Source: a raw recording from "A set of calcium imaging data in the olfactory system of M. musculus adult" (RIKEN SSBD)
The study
In vivo two-photon GCaMP imaging (Olympus FV1000) of sensory neuron cell bodies, their axon terminals in glomeruli, and mitral/tufted cells in adult mice. Activity is compared during nasal airflow (natural breathing, artificial sniffing or continuous flow) and during odors at several dilutions.

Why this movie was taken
It is one of many odor trials, not chosen for what it shows. The mouse is tracheotomized, with artificial sniffing (inferred, one cycle per 0.6 s). The indicator is GCaMP3 in mitral/tufted cells (dendrites in glomeruli, inferred). Odor: valeraldehyde 1:100 (inferred from a file label), for 12 s. Stimulus times are not recorded; onset at about 55 s is inferred, so the end would be near 67 s. Both panels show the same 290 x 24 µm strip, 0.66 µm per pixel (enlarged 3x). Top: fluorescence in gray, gamma 0.8, lightly smoothed. Bottom: dF/F against the mean of 48-53 s, 4 µm blur: black no change, red +30%, yellow +80%, white +150% or more, blue -25%, cyan -50%. There are 279 frames, 0.100 s apart, each the mean of 3 scans, from 48.0 to 75.8 s of an 81 s recording. There is no motion or bleaching correction, and detector offset is not subtracted.

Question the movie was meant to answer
Does fluorescence in this strip change around the odor exposure or with the sniff cycle, and if so where, when and in which direction?

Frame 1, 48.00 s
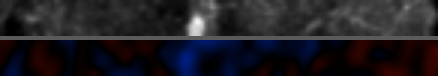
Mitral and tufted cells, the output neurons of the olfactory bulb, are being watched through GCaMP3, which brightens when calcium enters active cells. Each principal mitral or tufted cell typically sends an apical dendrite into one glomerulus, where sensory axons expressing one receptor type release glutamate. Periglomerular and short-axon cells inhibit this input and output, so an odor can raise calcium in some glomeruli and lower it in others. Artificial sniffing sets the rhythm of odor delivery, and in other work airflow alone can drive sensory neurons mechanically. The trial asks whether valeraldehyde, an aldehyde that often recruits dorsal glomeruli, changes this activity.

The tissue is now in its pre-odor baseline. Mottled neuropil with fine processes, probably dendrites, fills much of the strip, and darker gaps may be vessels or unlabelled cells. One compact body about 10 µm wide is far brighter, perhaps a tufted cell soma; high resting fluorescence could reflect strong expression, raised calcium or poor health. Calcium sits close to the reference mean: weak rises and dips are scattered, with the clearest dip beside the bright body, where slight tissue movement could also produce it. One frame cannot reveal sniff coupling.

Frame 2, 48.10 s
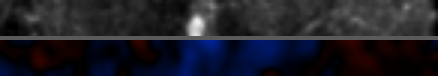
The mitral and tufted cells remain before the odor, and calcium is slightly lower through the middle of the strip in this tenth of a second. The weak dip beside the bright cell body now reaches more continuously into the neuropil on one side, over roughly 90 µm, and deepens from about 1-2% to about 5% below reference there. Patches toward both ends stay slightly above the reference mean.

The dip is shallow, but it is larger than the 1-2% changes in the neuropil of both ends over the same two frames, so it is not only photon noise. It is still no evidence of inhibition. The interval covers about a sixth of a sniff cycle, and a sniff-locked fall should continue over several frames and return every 0.6 s. A slight focus shift could also produce it. The bright body and the fine processes hold their places, which argues against a large sideways movement but not against a small axial one.

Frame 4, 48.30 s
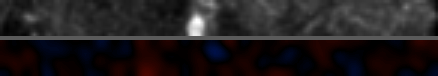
The mitral and tufted cells are still in their pre-odor baseline, and the shallow dip in the middle of the strip has largely gone. GCaMP3 fluorescence first recovered around the bright cell body, stayed low for another tenth of a second in the neuropil to one side, and then returned close to the reference mean. Only a small low patch remains beside the bright body, and the faint rises elsewhere change place from frame to frame, as noise would.

A dip lasting two or three frames fits a trough in a 0.6 s sniff rhythm, in which dendritic calcium would rise again as airflow renews sensory input. A brief axial shift or a laser or detector fluctuation could do the same, although the dip's confinement to the middle makes a uniform intensity change less likely. One recovery cannot decide; sniff coupling would need the dip to return in the same place near 48.7 s.

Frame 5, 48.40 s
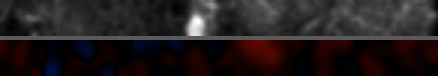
The mitral and tufted cells may be showing a small calcium rise in one patch of neuropil, still well before the odor. About 45 µm from the bright cell body, GCaMP3 fluorescence goes from near the reference mean to roughly 10-15% above it within 0.1 s. The patch is nearly 30 µm across and reaches the strip's edge, broader and stronger than the faint rises and dips elsewhere, while the bright body holds its place.

A compact rise of this size could come from apical dendrites sharing one glomerulus, only part of which would lie in this narrow strip. Glutamate from sensory axons, driven by airflow alone or by spontaneous firing, could depolarize them together. A slight axial shift or noise remains possible. Real GCaMP3 signal should fade over several frames, and a sniff-locked one should return here near 49.0 s, so this single frame does not yet establish an event.

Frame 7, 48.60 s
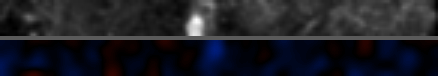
The mitral and tufted cell dendrites in the central neuropil have finished a brief, weak rise and are entering a second trough, as a sniff-driven input would produce. The patch that rose at 48.40 s averaged about 5% above reference, fell to about 1% within 0.1 s and lies 2% below it at 48.60 s. That is about half a sniff cycle from rise to trough, and it is not too quick for GCaMP3, whose signal decays in roughly 0.2 s in beating heart cells (PMC4630588). Neuropil toward both ends of the strip changes by only 1-3%.

The dip beside the bright cell body has also returned, reaching roughly 10-15%, about 0.6 s after it was first seen. That timing fits the sniff rhythm too, but one repeat is weak evidence. At 48.50 s the body's opposite flank rose as this side fell, the pattern expected if very bright tissue shifts by a fraction of a micrometre, so movement adds to the dip at this flank and it should not be read as inhibition.

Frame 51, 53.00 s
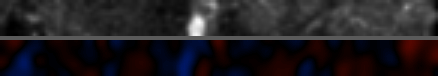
The mitral and tufted cell dendrites in the central neuropil, about 25-80 µm from the bright cell body, are cycling with the artificial sniff before any odor. Over these seven or so cycles their GCaMP3 fluorescence peaks near 49.0, 49.6, 50.2, 50.8, 52.0 and 52.5 s and swings by about 4-13% each time, with no change in the mean. Neuropil nearer either end of the strip changes by only about 1-6% and without that rhythm.

Airflow probably drives this, since olfactory sensory neurons also respond to pressure changes in the nose (PMC8007577) and tufted cells in particular lock to the sniff without odor (PMC7378796). Movement is a weaker explanation: the body's position drifts but shows no 0.6 s rhythm, and an axial pulsation should also have moved the signal in the end neuropil. The rhythm's confinement suggests a separate glomerular territory.

The flank of the bright body that was low at 48.60 s is now partly raised, while the opposite flank stays low. The body has moved by roughly half a micrometre, so slow tissue drift explains these paired changes.

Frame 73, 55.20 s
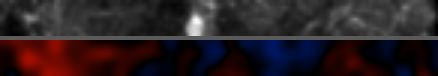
Mitral and tufted cell dendrites probably begin responding to valeraldehyde here, close to the inferred odor onset. Until then the central neuropil kept its airflow rhythm, with rises of about 7-13% near 53.2, 53.8 and 54.4 s, while both ends stayed near baseline. Then, between 55.10 and 55.20 s, GCaMP3 fluorescence rose together across much of the neuropil on one side of the bright cell body, by perhaps 15-20% where strongest, about 80-120 µm from the body. This is a new place for a rise, as expected if a first odorized inhalation makes sensory axons release glutamate onto dendrites of one or more glomeruli.

Neuropil 30-80 µm from the body on the other side is about 5% low, no lower than its own sniff troughs, so this shows no inhibition.

Movement remains a rival: the body has shifted about 1 µm toward the rising side, reversing its flank changes, and some fine processes look different, suggesting an axial shift too. Sideways drift alone would not brighten so broad an area. A true response should persist or build over the next sniffs.

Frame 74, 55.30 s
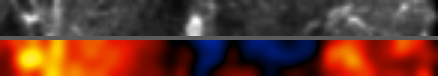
Valeraldehyde now appears to be strongly driving mitral and tufted cell dendrites in two separate territories, about 0.1 s after the first rise. On the side that rose first, GCaMP3 fluorescence jumps from about 15-20% to roughly 80% or more above reference at a bright process about 110 µm from the bright cell body and nearly as high along a neighbouring process, while the surrounding neuropil gains 25-45%. On the other side, beyond about 85 µm, neuropil and curved processes go from near baseline to as much as 50-60%.

The bright body stays in place and tissue between the territories does not brighten, so movement, the rival at 55.20 s, cannot easily explain this. Separate patches fit glomeruli whose sensory axons release glutamate during the same inhalation. The opposite territory was already about 3-4% up near its curved process at 55.20 s, so any lag behind the first is shorter than these 0.1 s steps can resolve.

Neuropil 30-80 µm from the body remains about 5-10% low, no deeper than before; this shows selectivity, not yet inhibition.

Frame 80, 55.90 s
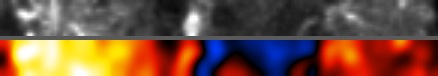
The mitral and tufted cell dendrites complete one odor-driven calcium cycle and begin another, now showing a plausible sniff rhythm. In the territory that responded first, GCaMP3 fluorescence climbed to roughly 65-120% above reference by 55.50 s, eased through 55.80 s, then rose again at 55.90 s. The opposite territory peaked near 70-80% along its processes at 55.40-55.50 s and fell to about 20-50%, recovering only slightly.

The second upswing comes about 0.7 s after the first, fitting the 0.6 s sniff cycle: each odorized inhalation probably renews glutamate release before calcium has cleared. Calcium therefore carries over more in the first territory, perhaps through stronger or longer input, while weaker drive or local inhibition could explain the other's faster fall.

The central neuropil loses its airflow-driven rise just as its neighbours are excited, and settles about 6% below reference, with its lowest part at 15-20%. Suppression by active neighbouring glomeruli could do this. The tissue also shifts 2-3 µm here, which accounts for the bright body's raised and lowered flanks and exaggerates the local depth, but allowing for that shift leaves the central fall in place.

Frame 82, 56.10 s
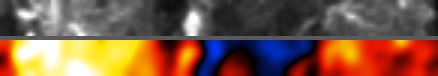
The mitral and tufted cell dendrites reach the peak of their second odor-driven calcium cycle, about 0.6 s after the first, which strengthens the case for sniff coupling. In the first territory, GCaMP3 fluorescence climbs past 150% above reference along the bright processes by 56.00 s, above the first peak, then levels off there, while neuropil nearer the bright cell body still gains slightly. Calcium left from the previous inhalation probably adds to the new influx, though stronger glutamate release as odor builds up could contribute.

The opposite territory also rises, to about 45% on average near its curved process and 70-75% at its brightest, with its far edge still brightening at 56.10 s. Averaged over the territory this second peak is only about two-thirds of the first, although calcium had not fully cleared in between, so drive is already weakening there while it grows in the first territory. Faster adaptation of its sensory input or inhibition could cause that.

The bright body barely moves, so displacement does not explain these rises. The central neuropil stays about 4-8% below reference on average and shows no rise of the size it made before the odor, which suggests suppression of its airflow-driven input.

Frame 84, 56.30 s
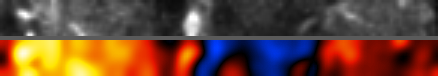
The mitral and tufted cell dendrites are clearing calcium after the second odor-driven peak, in both territories together. In the first, GCaMP3 fluorescence along the brightest processes falls from above 150% to roughly 90-130% over reference within 0.2 s, and the neuropil nearer the bright cell body from about 80-100% to 50-70%. The opposite territory drops from 60-80% to about 40-50% at its curved process, while its outer neuropil roughly halves to 15%.

Glutamate release has probably waned between inhalations, letting pumps and exchangers lower calcium. The opposite territory again loses the larger share of its signal, supporting briefer drive or stronger local inhibition there, though GCaMP3's nonlinear response could distort that comparison. The first territory will probably enter the next inhalation, due near 56.5 s, still well above baseline.

The bright body and its flanks barely change, so sideways movement does not explain these falls. The low central neuropil deepens slightly, from about 8% to 12% below reference in its lower part, so its suppression outlasts the odor-driven peak on either side.

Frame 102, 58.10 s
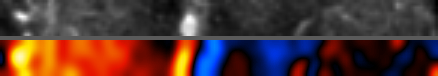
The mitral and tufted cell dendrites keep responding to valeraldehyde after three more sniff cycles, but the response is weakening unequally. At the same sniff phase as 56.30 s, the opposite territory has fallen from about 40-50% above reference to near baseline, while the first stays roughly 100% up at its brightest process and 30-60% across much of its neuropil. Within the latest cycle, the first territory dips at 57.60 s, peaks near 57.90 s and falls again. That peak comes 1.8 s after the one near 56.10 s, supporting 0.6 s sniff coupling; the opposite territory shows only a faint matching ripple.

Its loss probably reflects sensory adaptation, presynaptic inhibition of axon terminals or local inhibition; a falling odor concentration could also silence a lower-affinity receptor. Calcium carry-over did not keep building after the second inhalation.

The bright body has shifted further toward the first territory, explaining its stronger flank changes, and axial drift may contribute to the fading. The central neuropil stays about 5-10% below reference through these cycles and its sniff-locked swing has shrunk well below its pre-odor size. Allowing for the sideways shift does not remove this, so odor-evoked suppression of that territory is now the likelier reading.

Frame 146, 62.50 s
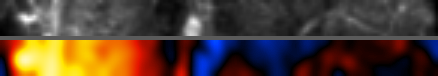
The first territory's mitral and tufted cell dendrites still respond with each artificial sniff about 7 s after odor onset, while the opposite territory keeps only a small response. Across the latest cycle, first-territory neuropil peaks near 62.00 s at about 60-80% above reference, falls to roughly 35-50% by 62.30 s and climbs again by 62.50 s; its brightest process approaches 140% at the peak. That peak falls seven 0.6 s cycles after the one near 57.90 s.

At matched phase, 62.20 s equals or exceeds 58.10 s, so the weakening noted then did not continue here. Sensory axons probably still release glutamate at each inhalation. The opposite territory is not silent: it rises to about 6-14% on each sniff and falls back to 2-5%, in step with the first, so adaptation or inhibition has reduced its drive without abolishing it.

The central neuropil remains on average about 5% below reference, with sniff-locked swings about half their pre-odor size that peak 0.1-0.2 s after the first territory. Its suppression therefore lasts, although it is shallow. The bright body has moved back about 3 µm, removing most of its raised flank; this and a possible focus shift weaken amplitude comparisons but cannot easily explain the cycle.

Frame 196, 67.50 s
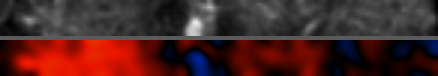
The first territory's mitral and tufted cells lose their strong sniff-driven input here, as expected when valeraldehyde ends near 67 s. At 66.80-66.90 s their dendrites still peak on schedule, with neuropil about 50-65% above reference and the brightest process near 130%, so strong drive survived nearly 12 s. GCaMP3 fluorescence then falls to about 25-30% by 67.30 s and stays there at 67.50 s, when the rhythm predicted another peak.

Glutamate release from sensory axons has probably dropped, leaving pumps and exchangers to clear calcium. Slow clearance, residual odor or weak airflow drive could hold the remainder; one missed peak cannot show complete offset.

The central neuropil does the opposite. It rises from about 5% below reference at 67.20 s to about 10% above it at 67.50 s, on its own sniff schedule and at the size of its pre-odor rises. The bright body hardly moves sideways, so this is probably release from odor-evoked suppression as its neighbours fall quiet, with airflow again driving it. A focus change is not excluded by one rise. The opposite territory has lost its small sniff response and lies near baseline.

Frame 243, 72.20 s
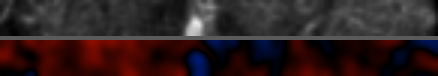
The first territory's mitral and tufted cells pass through a fading, rhythmic tail and are almost back at rest about 5 s after the inferred odor end. After the missed peak, GCaMP3 fluorescence in its neuropil rises again to about 40% above reference at 67.80 s and 30% at 68.40 s, then to about 20% near 69.0 s and 11-16% on later cycles, with troughs falling to 2-6% by 71.70-71.80 s. The missed peak was therefore the start of offset, but input did not stop at once: residual odor or airflow probably kept evoking smaller releases of glutamate.

These rises still come every 0.6 s, but about 0.4 s later than the odor-driven schedule predicts, so they follow a different phase of the sniff. The central neuropil swings in nearly opposite phase, peaking about every 0.6 s near 68.2, 68.7, 69.3, 70.5, 71.1 and 71.7 s, and averages about 7% above reference until 70.2 s. That return of its pre-odor rhythm supports relief from suppression at 67.50 s.

The tissue moves about 2-3 µm between 68.1 and 70.3 s, which alters the bright body's flanks, but its position has no 0.6 s rhythm to produce these swings. The opposite territory stays near baseline, and neither odor-excited territory shows a clear undershoot.

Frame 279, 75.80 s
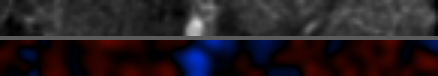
The first territory's mitral and tufted cells are back at rest about 9 s after the inferred odor end. GCaMP3 fluorescence in their dendrites has settled from about 11% above reference to within about 5% of it, so the odor-evoked calcium has cleared without a lasting undershoot. The opposite territory also stays near baseline.

The sniff rhythm survives, now largest in the central neuropil, which rises to about 5-8% above reference every 0.6 s, near 72.9, 73.5, 74.1, 74.7 and 75.3 s, as it did before the odor. The first territory keeps a smaller ripple of a few percent in nearly opposite phase: it dips at 75.40 s while the centre is high and recovers by 75.60-75.70 s. Airflow probably drives both, reaching the two receptor populations at different phases of the sniff. The tissue's position shows no such rhythm, though small axial movement cannot be fully excluded.

The bright body dims to roughly 15-20% below reference, mostly within 0.2 s and as the tissue shifts about 1 µm, which is too fast for bleaching and suggests movement rather than falling calcium. Overall, the trial supports selective, sniff-locked excitation of two territories and shallow, reversible suppression of the one between them.

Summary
Sensory axons expressing one odorant receptor type converge on glomeruli and release glutamate onto mitral/tufted cell dendrites, where GCaMP3 reports the resulting calcium. Before odor, only the central neuropil, between two later odor-responsive territories, cycled with the 0.6 s sniff, by about 4-15%, probably because airflow alone excites its sensory neurons. At 55.2-55.3 s calcium rose in the two flanking territories, and by 56.0-56.1 s the second cycle took the first territory's brightest processes past 150% above reference. Rises then recurred every 0.6 s, probably because each odorized inhalation renewed glutamate release before calcium had cleared. The opposite territory fell near baseline by 57-58 s but kept a small sniff response, whereas the first cycled strongly until about 67 s. Meanwhile the central neuropil dropped about 5% below reference and its rhythm halved. At odor end the first territory fell, gave smaller rises at 67.8 and 68.4 s and cleared by about 72 s, while the central rhythm returned at once. Adaptation or inhibition could explain the fading and the suppression, but the movie reports neither mechanism.

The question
Yes, in both directions. Fluorescence rises around the inferred odor exposure in the first territory (55.2 to about 67 s, with a tail to about 72 s) and in the opposite one (strongly at 55.3-56.5 s, then 5-14% per sniff until 67 s). It falls in the central neuropil, by about 5% on average from 55.7 to 67.3 s and 8% in its middle. The fall survives correction for sideways movement and appears in three other trials (4-11% on average), including one with little movement at onset. Sniff coupling is clear during odor and, centrally, before and after it: all four trials show the same ripple, and tissue position has no such rhythm. Small axial movement is not fully excluded, inhalation times are inferred, and without a blank or another odor valeraldehyde specificity is unproven.

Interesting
1. The two odor-excited territories start within about 0.1 s of each other, but the opposite one falls to about two-thirds at the second sniff and to a small ripple within 2 s, while the first persists. All four trials show this, so I am confident of the divergence. Receptors may differ in affinity or adaptation, or local inhibition may differ. Varying concentration, imaging sensory terminals and blocking GABA receptors would separate these causes.

2. The central territory responds to airflow but is suppressed by odor, then recovers on the next sniff after offset. Interglomerular inhibition is one explanation; excitation of some mitral/tufted glomeruli with suppression of others is known in mice (PMC11908152). Reduced sensory input to that glomerulus is another. Confidence is fairly high that it happens, low on the cause. Imaging its sensory terminals during odor would tell.

3. After offset the first territory's small rises come about 0.4 s late relative to its odor-driven schedule, nearly opposite in phase to the central rhythm, in all four trials. Odor and airflow may therefore drive the same dendrites at different sniff phases, or residual odor may arrive later. Confidence is good for the timing. Recording nasal pressure and odor with a photoionization detector would test this.

4. The bright cell body carries a sniff-locked ripple of only about 3-4%, in step with the central neuropil, and no large odor response. It may belong to that territory, be near indicator saturation, or simply collect light from dendrites around it. Confidence is low because it moves and lies at the strip's edge.

